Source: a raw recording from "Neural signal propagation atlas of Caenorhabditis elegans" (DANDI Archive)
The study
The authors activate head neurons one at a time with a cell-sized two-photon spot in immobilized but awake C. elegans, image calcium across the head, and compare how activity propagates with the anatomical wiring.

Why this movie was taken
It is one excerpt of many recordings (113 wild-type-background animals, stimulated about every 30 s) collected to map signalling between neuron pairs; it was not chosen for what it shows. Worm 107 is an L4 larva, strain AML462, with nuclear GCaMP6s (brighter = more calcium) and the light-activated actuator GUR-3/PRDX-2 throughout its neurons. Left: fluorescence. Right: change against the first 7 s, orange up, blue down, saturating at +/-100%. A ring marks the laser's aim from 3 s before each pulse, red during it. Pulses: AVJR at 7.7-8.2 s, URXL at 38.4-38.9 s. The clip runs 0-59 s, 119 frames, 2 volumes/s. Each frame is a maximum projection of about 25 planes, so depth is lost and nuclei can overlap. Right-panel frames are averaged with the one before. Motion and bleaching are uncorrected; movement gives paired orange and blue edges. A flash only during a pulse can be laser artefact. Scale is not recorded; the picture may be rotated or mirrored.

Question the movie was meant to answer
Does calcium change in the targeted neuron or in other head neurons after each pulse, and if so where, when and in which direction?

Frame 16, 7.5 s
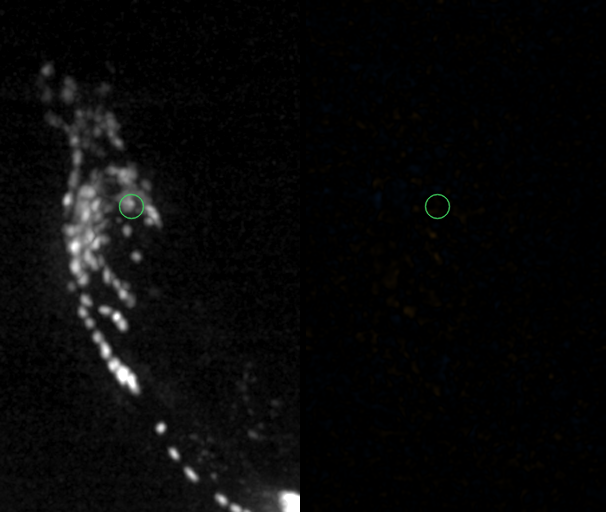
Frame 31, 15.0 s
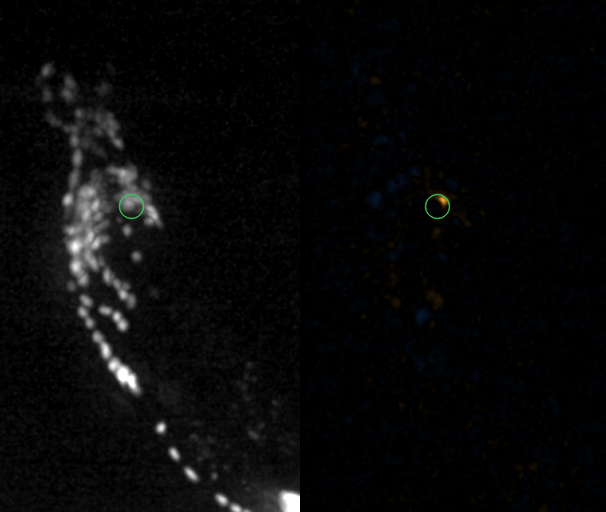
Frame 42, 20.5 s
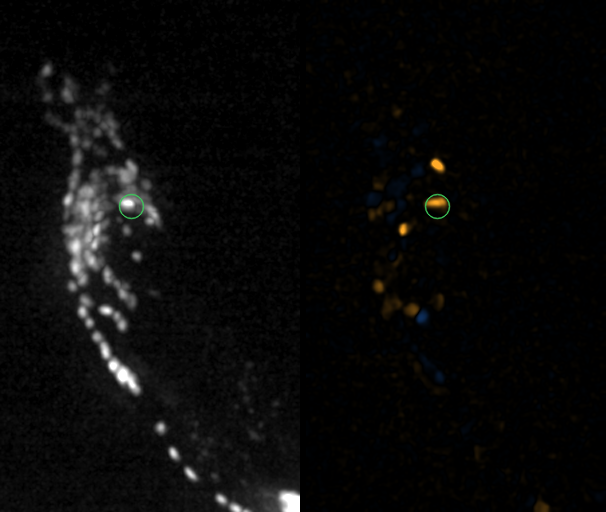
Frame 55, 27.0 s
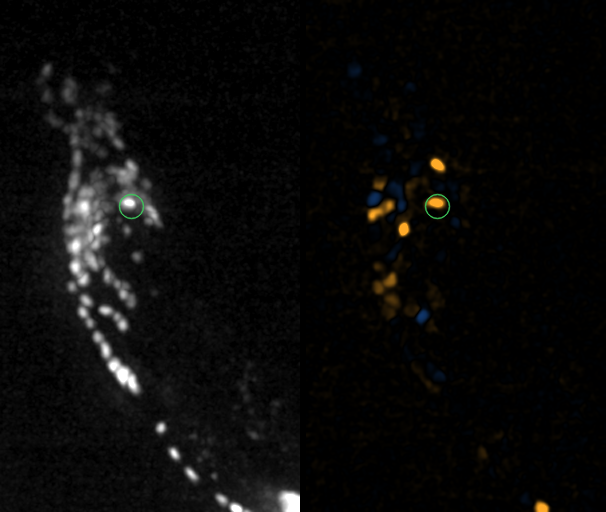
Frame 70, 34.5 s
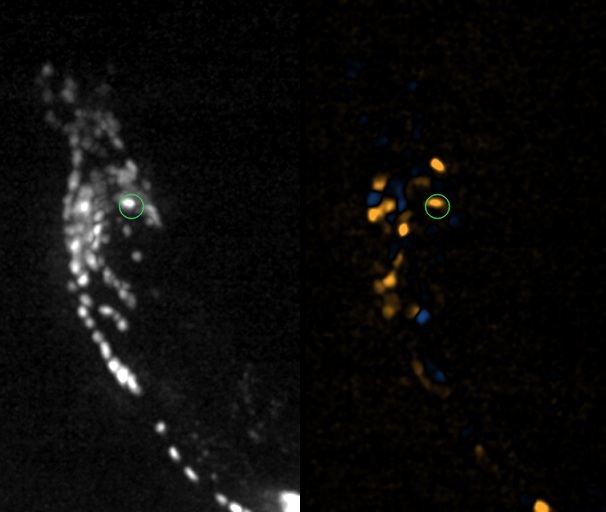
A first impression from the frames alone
Slow handoff: the early responder stops climbing as its neighbour switches on. Seen: the edge nucleus, probably AVJR, ramps from about 9.5-10 s. It levels off at 15-17 s, just as the central nucleus starts at about 16 s, and then fades while the neighbour stays high. Inference: a slow build-up in AVJR may have crossed a threshold that recruited a neighbour able to hold its own activity, and AVJR may then have been switched off by feedback. Coincidence with a spontaneous transition is the main alternative. A delay of about 8 s is long for a direct fast synapse and would suit peptide or regenerative signalling.

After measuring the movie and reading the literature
Slow response, then several head nuclei switch on
After one laser pulse aimed at one worm neuron, a small nucleus near the aim point brightened slowly and then faded, and about 8 seconds after the pulse a brighter neighbour and a few more distant spots came on; this single trial does not show that one caused the other.

The tests that the causal claim needs could not be run here: other AVJR pulses, sham times, named 3D traces and unc-31 worms. None of the five movies opened has an AVJR pulse. So this is 1 event of 1, and cause and mechanism are untested.

What is seen. A small nucleus at the edge of the AVJR ring rises 0.6-1.5 s after pulse start, peaks near 14.6 s and fades with a time constant of about 14-16 s. A central signal, possibly two cells, starts at about 15-15.5 s. They are separate: at 15.5 and 16.0 s a dark valley lies between edge and centre-left; later they merge, and drift is at most 0.35 px. The raw trace stays high to 17 s, so the first reader's levelling time is within error.

The feedback idea. No break in the edge fade improves the fit, and a break at 16 s would slow it, not speed it. Simulated breaks show the limit: a shut-off with a 3 s time constant at 16 s would be found 93% of the time, one of 8 s only 25%. A fast shut-off is therefore unlikely; a mild one is not excluded.

The neighbour is not alone. Of 19 candidate spots 7 passed the fit, starting 7.7-9.4 s after the pulse. Against my first reading, two of these are one clipped object at the frame edge that may not be a nucleus, so I no longer claim nerve-cord cells; and steepest rises spread over 6-20 s. 'Several spots start at about the same time' holds; 'brain-wide' and 'synchronous' do not.

Other movies. Spots stepping up 6-10 s after pulse 1 appear in w95 only; after pulse 2 in w95 and w43. w16 is too unstable to count.

Could the processing produce it? The projection loses depth, so overlapping cells, spill from the bright centre into the edge trace, and the two-cell centre are real limits. Right-panel averaging cannot explain the order, since timing came from the unaveraged left panel. The 95-count ceiling hides the centre's height. The 59 s excerpt leaves about 3 s of usable pre-pulse time, too little to estimate spontaneous switching.

The source reports AVJR evoking AVDR, and its Fig. 1e caption covers individual AVJR trials, which I could not view. It also warns that single-trial activity can mislead. PMC6624016 describes abrupt coordinated transitions in immobilized worms. What is left as new is the timing in one trial. Identity of the edge cell is open: it sits 9 px from the aim, though the URXL flash and response in this worm were also 5-7 px off.

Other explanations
These overlap and need not sum to 1.
1) Late AVJR->AVDR propagation. For: that pair is reported with wiring. Against: centre not named; about 8 s delay. 0.2.
2) The edge nucleus is not AVJR. For: it lies (6,-7) px from the aim, 9 px on screen, and a resting nucleus near (127,203) is closer. Against: only the edge spot rises promptly, and in this same worm the URXL pulse's flash and response lay (5,0) and (4,6) px off the ring. 0.25.
3) Feedback from the neighbour shortens the edge fade. Against: no break improves the fit; a break at 16 s would slow the fade (tau 8.8 then 16.7 s). The test would see a fast shut-off (tau 3 s at 16 s: 93% of simulations; 5 s: 65%) but not a mild one (8 s: 25%; 12 s: 2%), and neighbour light could mask some fall. 0.1 for any feedback; a fast shut-off is unlikely.
4) One moving nucleus or focus shift: drift at most 0.35 px and a valley at 15.5-16.0 s. 0.03.
5) Laser flash: signal outlasts the pulse by many seconds. 0.02.

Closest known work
Nearest: PMC10632145 (opened, passages): same dataset, AVJR->AVDR and variable responses. What is left as new is only the timing in this one trial: the neighbour's start within about 1-2 s of the early nucleus's plateau or peak. PMC6624016 (opened, passages): models immobilized recordings with abrupt coordinated transitions; similar to the late wave but without targeted pulses. PMC11228852 TWISP (opened, passages): GUR-3-evoked GCaMP6s rise and fall times resemble odour-evoked ones. PMC8479555 (opened, passages): AVH and AVJ lie in nearly identical positions. PMC13661047: search abstract only.

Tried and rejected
Percent-of-spots step count missed the visible wave. Ramp fits filtered by fit quality kept 7 of 19, so a steepest-step count over the whole clip was added. Difference images at pulse frames are contaminated by the ring colour change, so the blue channel was checked: no clear flash, but a faint rise inside the ring at 8.0-8.5 s that I cannot assign. No-break result on the edge fade: AIC difference +0.4 at best, with power now measured. Searches found nothing closer.

